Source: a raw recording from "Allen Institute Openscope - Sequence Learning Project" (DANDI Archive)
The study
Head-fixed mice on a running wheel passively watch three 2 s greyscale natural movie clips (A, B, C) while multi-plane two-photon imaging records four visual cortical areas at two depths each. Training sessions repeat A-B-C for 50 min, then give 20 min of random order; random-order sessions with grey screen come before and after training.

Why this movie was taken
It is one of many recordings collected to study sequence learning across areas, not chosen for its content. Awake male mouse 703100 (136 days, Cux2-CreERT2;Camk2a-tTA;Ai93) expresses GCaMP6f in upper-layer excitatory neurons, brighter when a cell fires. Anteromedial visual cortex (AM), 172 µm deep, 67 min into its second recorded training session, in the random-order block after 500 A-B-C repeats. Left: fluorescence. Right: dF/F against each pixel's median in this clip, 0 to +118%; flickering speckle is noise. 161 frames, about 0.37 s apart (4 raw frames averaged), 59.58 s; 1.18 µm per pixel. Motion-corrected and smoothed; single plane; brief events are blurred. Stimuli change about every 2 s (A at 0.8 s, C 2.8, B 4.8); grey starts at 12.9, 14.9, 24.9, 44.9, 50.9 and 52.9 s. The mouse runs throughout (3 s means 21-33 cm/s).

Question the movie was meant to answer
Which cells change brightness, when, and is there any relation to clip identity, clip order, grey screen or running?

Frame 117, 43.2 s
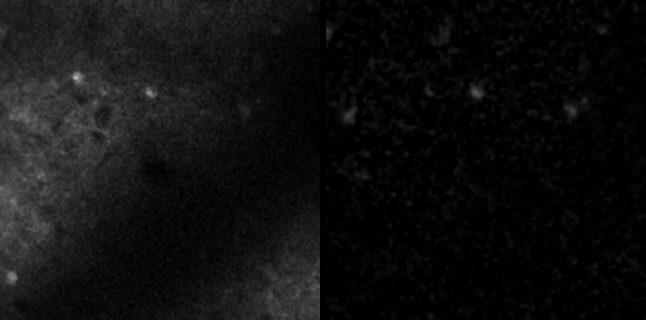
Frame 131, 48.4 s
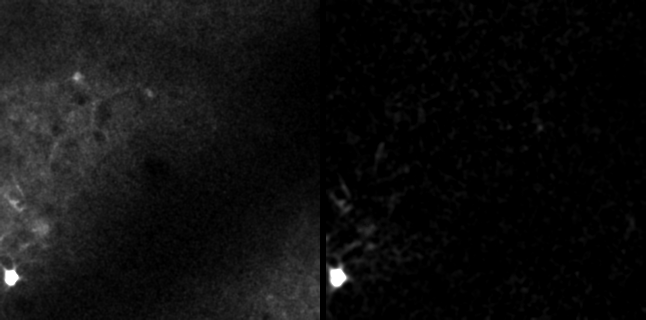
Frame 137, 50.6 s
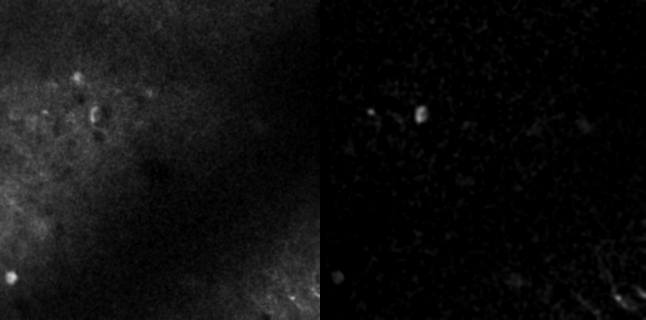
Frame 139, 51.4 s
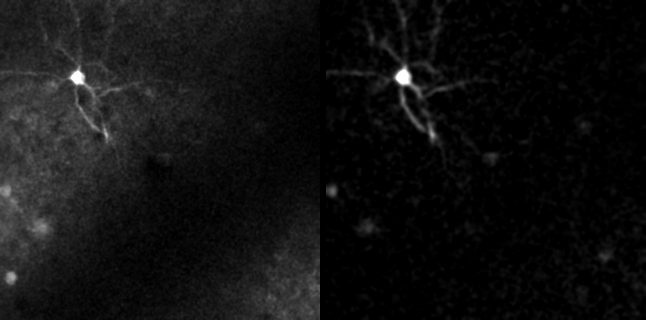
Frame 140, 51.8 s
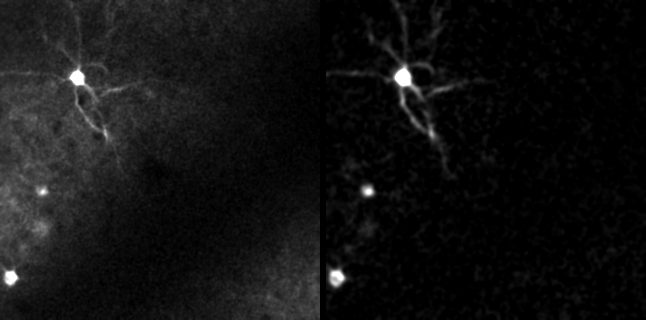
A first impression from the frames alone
A dendritic arbor responds in A and C clips only in the last third of the movie. Seen: branched processes light at 39.1, 43.9, 49.2, 50.6 and 59.6 s. They are not evident in earlier frames taken at similar moments of A: 7.4 s (about 0.6 s in) against 59.6 s (about 0.7 s in), and 33.9 s against 43.9 s (both about 1 s in). The notes record the arbor's recurrence but not its absence from the earlier A clips. Inference: the parent cell may have become responsive around 39 s through a change of excitability or rapid plasticity, or it may simply be an unreliable cell. A small drift in depth could also bring thin branches into the plane, although familiar cells and dark gaps look unchanged.

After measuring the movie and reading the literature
A neuron's branches wake up partway through
In one 60-second recording from a running mouse, one set of nerve-cell branches stayed dark through 11 showings of two film clips and then lit up in 5 of the next 6; the microscope plane had not moved, but a week later the same branches fired only once in a minute, in a different clip, so a temporarily more active, unreliable cell is a better account than learning, although the cause is untested.

The cause cannot be settled here: the whole-session trace, fine running speed, pupil and z-stack are missing. What is seen is one arbor in one minute. Its trace stays within noise for 38.7 s and then rises in A at 38.9 and 42.9 s, twice in C at 48.9 s, weakly in C at 54.9 s and in A at 58.9 s: 5 of 6 A/C clips, after 0 of 11. None of 14 B or grey presentations has an onset. The reader missed the event at 55.1 s and the failure at C 46.9 s.

This is not made by processing. The undivided left panel shows it; a template from another week's movie, with a baseline from early frames only, finds the same events; and half-size events injected into early frames are detected 104 times of 104. Events under a quarter size could be lost to averaging. The plane is stable: resting texture before and after 39 s correlates at 0.989, shifts are 0.1 pixel or less, and resting brightness does not rise.

Several measurements go against a newly learned response. In the same field seven days later the branches are recognisable but fire once in a minute, late in a B clip, with no event starting in 8 A or 6 C clips. The A/C preference is weak and was chosen after the fact (p 0.036). The arbor is the most clustered of 30 regions in its movie (family-wise p 0.017), but among about 150 regions in six movies another is almost as clustered in the opposite direction, so chance is a live rival.

Running is a confound but not a complete answer. Responses came at 30-33 cm/s and 11 of 12 failures at 21-29. Yet once time is removed speed explains little (partial r 0.11), and the event a week later came at 23 cm/s. Time and speed cannot be separated with 17 clips.

My reading, inferred and not shown, is an unreliable cell in a temporarily higher-gain state, with or without help from running. The nearest paper I opened, PMC8397750, reports movie responses in V1 that are stable in timing and unstable in gain; PMC9481246 ties changes between repeats to behavioural state; PMC8967903 reports mixed running tuning in VISam. What remains new is a single example in an AM arbor. The dataset record does not mention it and no source paper was found.

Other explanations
(1) Chance clustering picked afterwards, about 18%. For: 1 arbor chosen by eye; 3 of about 150 ROIs below 0.01 and one other near 0.001. Against: family-wise p 0.017 in this movie. (2) Rapid plasticity or lasting excitability change, about 6%. For: 0/11 then 5/6, with no graded early response (z 0.10 +/- 0.12). Against: no large preceding event in the imaged branches; not seen a week later (0 of 14 A/C clips). Test needed, rest-of-session trace, not available. (3) Gaze or pupil change bringing clip content into the receptive field, about 4%; untested. Weakly for: two A-preferring ROIs, (96,153) and (88,151), begin only at A 26.9 s (0.012 and 0.041); against: 12 s earlier than the arbor, and other ROIs respond to early A clips. (4) Depth or lateral drift, about 1%: a check. (5) Display, averaging, baseline or selection artefact, about 1%: the undivided left panel shows it, an early-only baseline and an independent template give the same events. Four-frame averaging could hide early events below about a quarter of full size, not full-size ones. The 60 s excerpt is a real limit: it cannot tell a lasting switch from one active bout among many.

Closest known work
Nearest: PMC8397750 (opened passages): mouse V1 two-photon responses to repeated natural movies are sparse episodes, stable in timing and unstable in gain, with high trial-to-trial variability. Same: strong-or-absent response to the same clip and a different response a week later. Differs: V1, population and week-scale analysis; in the passages read, no abrupt 20 s bout and no dendritic arbor in AM. PMC9481246 (opened passages): behavioural state accounts for much of the change in movie representations between repeats. Differs: population electrophysiology. PMC8967903 (opened passages): VISam cells are tuned positively, negatively or non-monotonically to running; VISam average is negative. Differs: no step change in the passages read. PMC8397766 (opened passages): movie responses drift over weeks in V1. PMC4534383 (opened passages): shared gain and offset fluctuations. PMC10849505 (opened passages): sequence learning in V1 L2/3; no abrupt within-session onset in the passages read. PMC13247236 (abstract only): plateau-linked rapid tuning in hippocampal CA1, an analogue only. Left as new: this one example, an arbor in AM changing from 0/11 to 5/6 within a minute.

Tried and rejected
Small early events: none above z 2.3, average z 0.10 +/- 0.12. Focus drift and rising resting fluorescence: rejected. Field-wide step: active ROI-frames per 10 s are 70, 85, 72, 71, 52, 122, so no step at 39 s, though the last 10 s are busiest. Soma in the field: no ROI outside the arbor correlates above 0.41. Running as sole gate: not supported. Persistence a week later: not found. A check gave no output and was rerun as a check. Corrected from the first draft: rec_16015670 has 8 A clips, not 7; running lowered after the 23 cm/s event was checked.

